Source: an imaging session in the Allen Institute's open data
# When the mouse stops running, its visual cortex answers the gaps

For 27 minutes a mouse watched one striped pattern flash on and off in a steady rhythm. While it ran, activity in its visual cortex rose with the stripes and fell in the gaps. When it stood still, the largest peak of each cycle built up while the screen was blank and crested just as the next flash was due. That looks like anticipation. The evidence here favours a rebound from the previous flash, cut short by the next one, and strongest in a still mouse at middling arousal.

This mouse shows the effect well because it alternated between hard running and rest, then sank into 20 minutes of near immobility. Its changes of state also pushed shallow and deep neurons in opposite directions. And a sideways shift of the eye changed which cells answered the stripes about as much as stopping did.

## The circuit and the experiment

Primary visual cortex (V1) receives the eye's signals through the thalamus, mainly in layer 4. Layers 2 and 3, above it, pass them to other areas, including the neighbouring lateromedial area (LM). Layer 5, below, sends output to the rest of the brain. Arousal systems act on every one of these stages.

The session comes from the Allen Institute's OpenScope project. A three-month-old male mouse carried a calcium indicator, jGCaMP8s, concentrated in the cell bodies of both excitatory and inhibitory neurons. For 73 minutes, 1,313 neurons in V1 and 846 in LM were imaged about 9.5 times a second, at four depths per area. The depths, 65 to 405 µm, span roughly the top of layer 2 to upper layer 5. Activity is given as percent change in fluorescence (ΔF/F), and differences between two such values as points.

The mouse was head-fixed on a disc, with no task. In the main block a drifting grating appeared for 0.37 s, followed by a blank gap of 0.33 s. About 6% of cycles broke the rhythm with an early, late or missing grating. Other blocks showed 14 directions of motion in mixed order at the same rhythm, or the same grating with random gaps. Stimulus-specific activity began within about 0.1 s of onset in early, middle and late blocks, so the odd timing described below is not a clock error.

The mouse ran for 64% of the session, at a median 27 cm/s. Between minutes 29 and 49 it was still 96% of the time. Pupil width, the gauge of arousal used here, is given relative to its width during running. In that stretch it dipped below 40%.

## 1. At rest, the population rebounds in the gaps

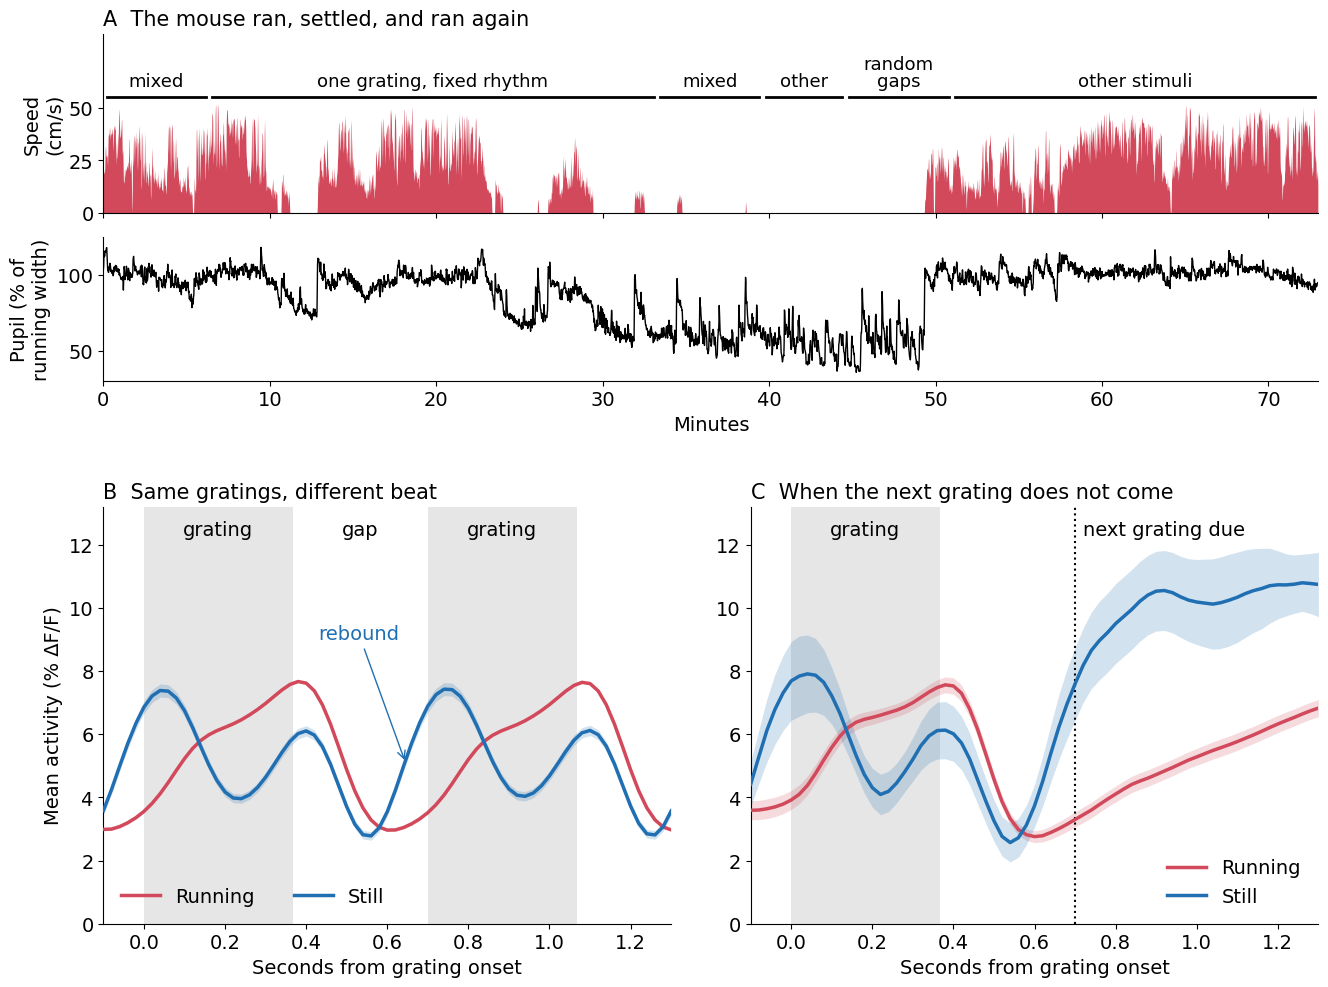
During running, the population produced one wave of activity per cycle, peaking as the grating ended (panel B; bands and error bars in all figures are standard errors). At rest it produced two. Activity fell to a trough about 0.18 s after the grating vanished, then climbed steeply to a peak at about 0.37 s. This peak reached 7.4% ΔF/F, against 6.0% for the peak driven by the grating itself.

I call the climb from the trough to the end of the usual gap the rebound. It averaged +2.9 points at rest and −0.5 during running, and it appeared at all depths in both areas. At rest, 45% of cells reached their peak for the cycle around the end of the gap. During running, 13% did.

The rebound was nearly the same size in four separate rests, and was absent in the runs between them. It took about 10 s to develop after a stop and largely disappeared within 5 s of a start. It did not need the next grating: on 25 occasions when that grating came late or not at all, the rebound still measured 2.9 ± 0.9 points. The surrounding tissue rebounded too, but half of all cells kept the effect with that background fully subtracted.

The crest, however, depended on the next grating. In 13 gaps that lasted a second or more, resting activity climbed past the due time to about 10.5% ΔF/F and stayed there (panel C). A punctual grating therefore pushed the resting population down before driving it up. During running, activity also climbed through long gaps, but slowly, reaching 7% after a second.

My guess is that each grating recruits inhibition, from which the resting cortex escapes quickly and collectively. Visual stimuli can also set off 3–5 Hz swings of membrane potential in mouse V1 (Einstein and colleagues, Journal of Neuroscience, 2017), a rhythm tied to the loop between cortex and thalamus (Nestvogel and McCormick, Neuron, 2022). Such swings could shape the trough, though imaging at this speed resolves them poorly. A single swing would not explain the plateau.

## 2. In deeper quiet, the grating takes over

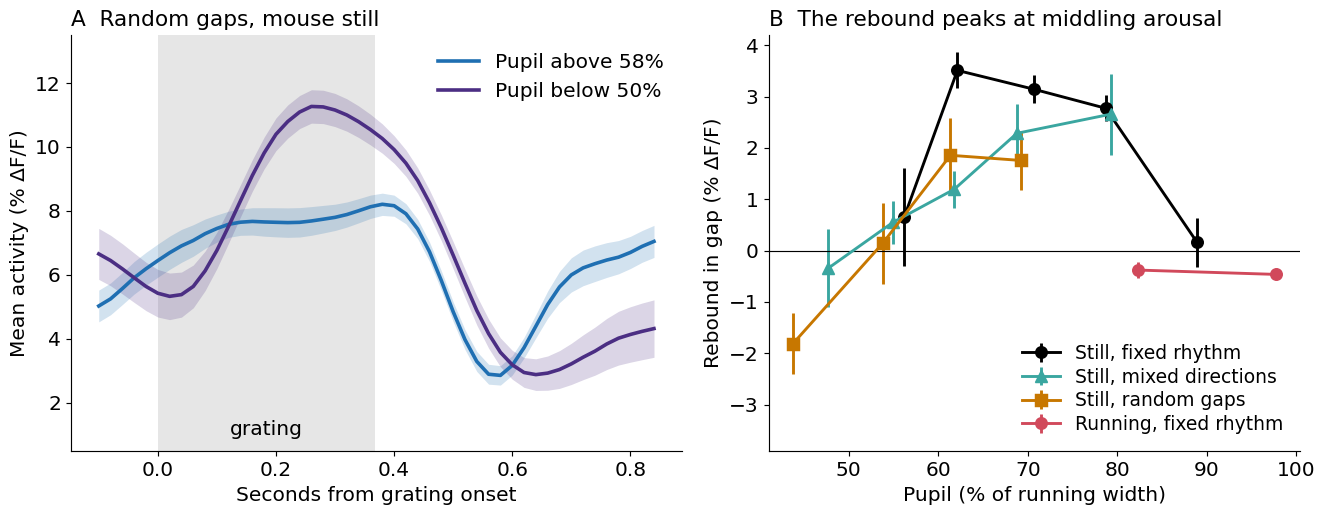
Stillness was not a single condition. The rebound was strongest when the pupil was at about 60 to 85% of its running width (panel B). When the mouse stood still with a wide pupil, mostly just after running, the rebound was only 0.2 ± 0.5 points. It was also absent during running with a pupil near 80%, so neither stillness nor pupil size alone predicted it.

At the other extreme, with the pupil below half its running width, the rebound failed again and the grating took over. In the block with random gaps, activity late in the grating reached 10.6% ΔF/F at the smallest pupils, against 7.1% at pupils of 66 to 75%. A prolonged lull followed this large response (panel A). From trial to trial, a smaller pupil went with more activity during the grating (correlation −0.40), even though it admits less light. The block of mixed directions showed the same trend more weakly.

The random gaps also test anticipation. With no rhythm to learn, the population still rebounded at about the same delay when the pupil was in the middle range. The rebound was smaller, however: 1.8 points against 3.3 in the main block, at pupils of 58 to 75%. It levelled off at 6.5% ΔF/F, well short of the main block's plateau. Yet the mixed directions, which kept the rhythm, gave only about 1.5 points. Regular timing is therefore unnecessary, and did not by itself enlarge the rebound. The main block's advantage could come from expecting one particular grating, from its dense repetition, or from the block's earlier place in the session.

Head-fixed mice often fall asleep during imaging (Turner and colleagues, eLife, 2020). A large response followed by a lull would fit a drowsy cortex that alternates between collective activity and silence. Without electrical recordings, sleep here is a guess.

## 3. Running quiets the top of the cortex and, at first, lifts the depths

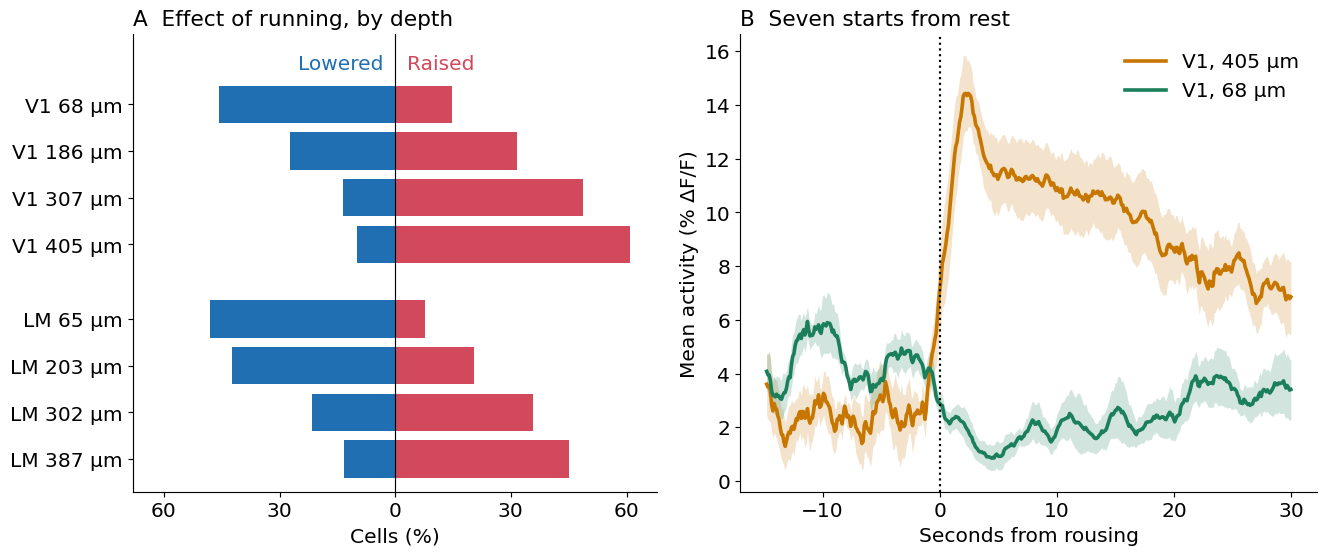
Running is best known for boosting visual responses. Here it raised activity during the grating but left the total about the same: firing inferred from the calcium signal was 6% lower during running than at rest. That total hid large changes in single cells. Under the same repeated grating, running raised fluorescence in 36% of neurons and lowered it in 25%.

Depth set the balance (panel A). At 68 µm in V1, running lowered 46% of cells and raised 15%. At 405 µm it lowered 10% and raised 61%. LM repeated the gradient, from 48% lowered and 8% raised at the top to 13% and 45% at the bottom. Cells largely kept their sign. Of the modulated cells, 92% did so with eye position matched, and 77% did so at a separate start of running in a later block. At that later start, though, the top of LM showed no net fall.

The split was sharpest when the mouse roused itself to run (panel B). On all seven occasions deep V1 surged, on average from 2.5% to 12.6% ΔF/F. On all seven, shallow V1 fell, on average from 4.7% to 1.4%. Only the fall lasted. Inferred firing in deep V1 was 1.7 times its resting level in the first 30 s of a run and back at that level after a minute. In shallow V1 it stayed halved.

The two effects could come apart. During 41 pupil dilations without running, shallow V1 dipped 33 times, while deep V1 changed little. Arousal alone seems enough to quiet the top. The deep surge seems to need movement or stronger arousal.

They also differed in form. Shallow cells lost discrete calcium transients, from 4.1 a minute at rest to 1.4 during running. Deep cells raised their sustained level with no overall gain in large transients. That could be steady firing, but a sustained level is more vulnerable to tissue movement and background light, so the deep percentages are the less secure ones.

In auditory cortex, activating layer 5 suppresses the superficial layers (Nature Communications, 2022, PMC9095870). A similar circuit could contribute at the start of a run. It would not explain the shallow dips that came without a deep surge, for which a direct action of arousal signals on local inhibition is my guess.

## 4. A shift of the eye changes which cells answer

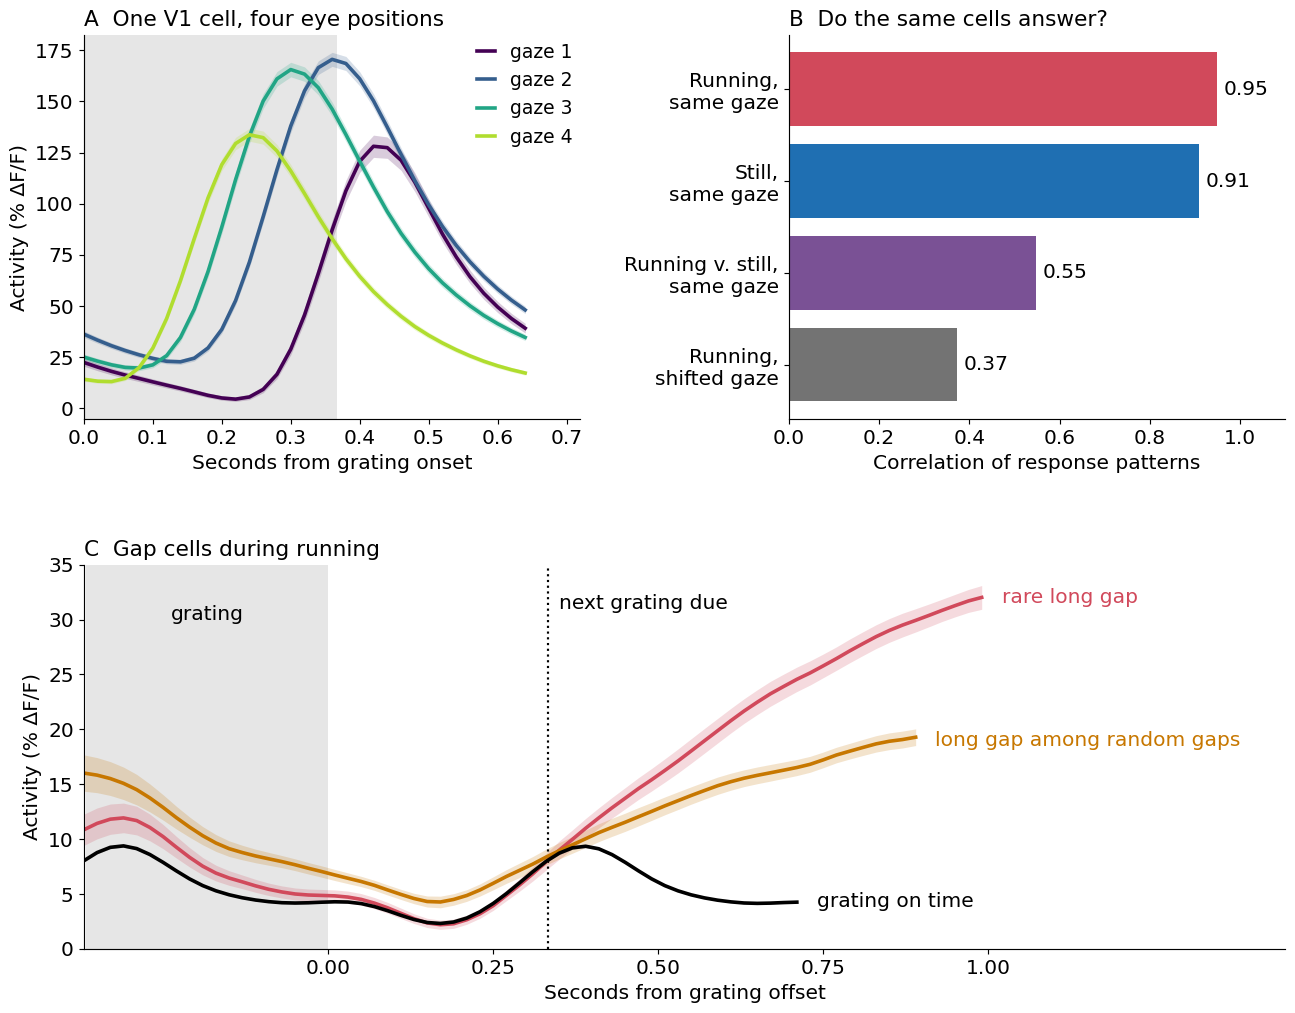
The grating was identical on the screen every time, but the eye moved. It jumped between horizontal positions during running and drifted slowly during rest.

With state and gaze held fixed, the pattern of responses across cells was highly repeatable, with correlations of 0.95 during running and 0.91 at rest (panel B). Between running and rest at the same gaze, the correlation fell to 0.55. Between the two ends of the usual gaze range, with the mouse running throughout, it fell to 0.37. Counting only the rise from just before each grating, gaze and state mattered equally (both about 0.6). Of 645 cells that preferred the grating to the blank, 55% changed their response more than twofold between those eye positions. The population average changed by about 3%.

The change was immediate. Patterns a few seconds apart correlated at 0.62 when the eye stayed put, and at 0.17 across 29 gaze shifts. Gaze also mattered in the motionless mouse, so running speed does not explain it.

Response timing points to the cause (panel A). Across four successive eye positions, 180 of those 645 cells peaked steadily earlier, by a median 0.17 s in all. Only 11 shifted steadily the other way. This is the behaviour expected of simple cells, which fire when a bright or dark stripe crosses a particular spot on the retina. Moving the eye changes when that stripe arrives. Each flash began with the stripes in the same place and lasted only three quarters of a drift cycle, so for some cells the right stripe probably never arrived.

The gaze effect was strongest at 307 µm in V1, near the layer that receives thalamic input, where the correlation between eye positions was just 0.15. In the shallowest cells, state mattered more than gaze. The gaze effect was about half as large for stripes turned through a right angle, as expected if the eye then moves along them. Much of what looks like unreliable firing in these cells is probably a faithful report of a shifted image.

## 5. One cell in six climbs through a long gap

During running, when there was no fast population-wide rebound, 17% of neurons were more active late in a one-second gap than during the grating. These gap cells made up 22 to 23% of the two deeper V1 populations and 7 to 9% of the shallowest populations in the two areas.

They could pass for detectors of a missing stimulus, but they began to rise about 0.2 s after every grating, before anything had gone wrong (panel C above). A punctual grating cut the rise short. Otherwise it continued smoothly through the due time. Individual cells reached half their rise at delays from about 0.3 to 0.7 s. The climb was there from the block's first long gap and did not grow reliably with experience. The mouse did not change speed during these gaps.

In the mixed block 83% of gap cells were tuned for direction, and only 6 of those 299 preferred the repeated direction. Some were ordinary visual neurons facing the wrong stimulus, but only about 40% were clearly more active for their best direction than for a blank. The likely mechanism is release from inhibition recruited by the grating. Other studies likewise found that such ramps run uninterrupted through omissions (Science Advances, 2025, PMC12094227) and need no predictable timing (Science Advances, 2026, PMC13496207).

One result resists a complete dismissal of expectation. Gap cells exceeded their grating activity by 20 points in rare long gaps, but by only 9 when gaps were random. Some of this reflects a turnover of cells between blocks, since cells picked in the random block did better there (15 points against 12). Some advantage for the rhythmic block remains, though the mouse ran for only 100 s of the random block, straight after its long rest.

The grating-preferring cells showed little surprise during running. Their inferred firing was 17% higher after a rare long gap than after a normal one, and the same gap gave a similar gain in the random block. That suggests simple recovery from adaptation. At rest, 12 early gratings drew 69% more activity than punctual ones, but their response coincided with the expected time of the rebound.

## 6. Preferences hold for minutes and loosen over half an hour

The mixed directions were shown once at the start, during running, and again half an hour later, at rest. Each time 76% of cells distinguished among directions, and the overall strength of tuning was the same. The population identified which of 14 directions was on screen in 99% of running trials and 97% of resting trials. A readout learned during running still scored 91% at rest.

Single cells were less constant. Among 1,358 cells tuned both times, 80 to 84% kept their preferred orientation to within 22.5° between the halves of one block. Across blocks 69% did, where chance would give 39%. The median correlation between a cell's tuning curves fell from about 0.75 to 0.53.

State is not the whole explanation. At the end of the session the mouse ran again while viewing small grating patches. Among 171 cells that distinguished two of the patch orientations, 80% agreed with their recent resting preference and only 65% with their early running preference. Elapsed time seems to have mattered, whether through real change or through the 8 to 10 µm that the focus drifted. Gaze probably contributed too. Lasting fatigue for the repeated grating did not show: before and after more than 2,000 repeats, it drew 1.11 times the average response to other directions.

## 7. Activity is sparse, and rest makes it collective

The median neuron produced 3.2 clear calcium transients a minute, with the middle 80% of cells spanning 0.4 to 9.4. A typical transient reached about 90% ΔF/F and lasted 0.34 s at half height. A cell's largest transients were a little over twice its typical size. They came in clusters, with intervals 1.7 times as variable as those of a random process. These events probably represent bursts, and many single spikes will have been missed.

During running, 3.6% of cells produced a transient in a given stimulus cycle. Only 2% of cells did so on more than a quarter of cycles, and the busiest tenth supplied 52% of the total. At rest, 4.8% of cells took part in each cycle and the busiest tenth supplied 39%.

Resting cells also fluctuated together. The average trial-to-trial correlation between pairs of V1 neurons rose from 0.009 during steady running to 0.062 at rest. The correlation between the V1 and LM populations as wholes rose from 0.51 to 0.80. Shared background light may inflate these values: fully subtracting it halved the pair correlations but left the several-fold rise. A common slow input, or shared silences like the trough before the rebound, would produce this.

## What this session adds

In this one mouse, the identity of the stimulus stayed readable from the population in both running and rest. State set when in the cycle the cells fired and which depths were most active, while gaze and state together set which individual cells took part. Activity that climbs as a stimulus falls due, or grows when it is missing, arose here even without a rhythm to predict. Whether expectation adds something on top needs a comparison at matched arousal, gaze and time in the session, which this animal did not provide.

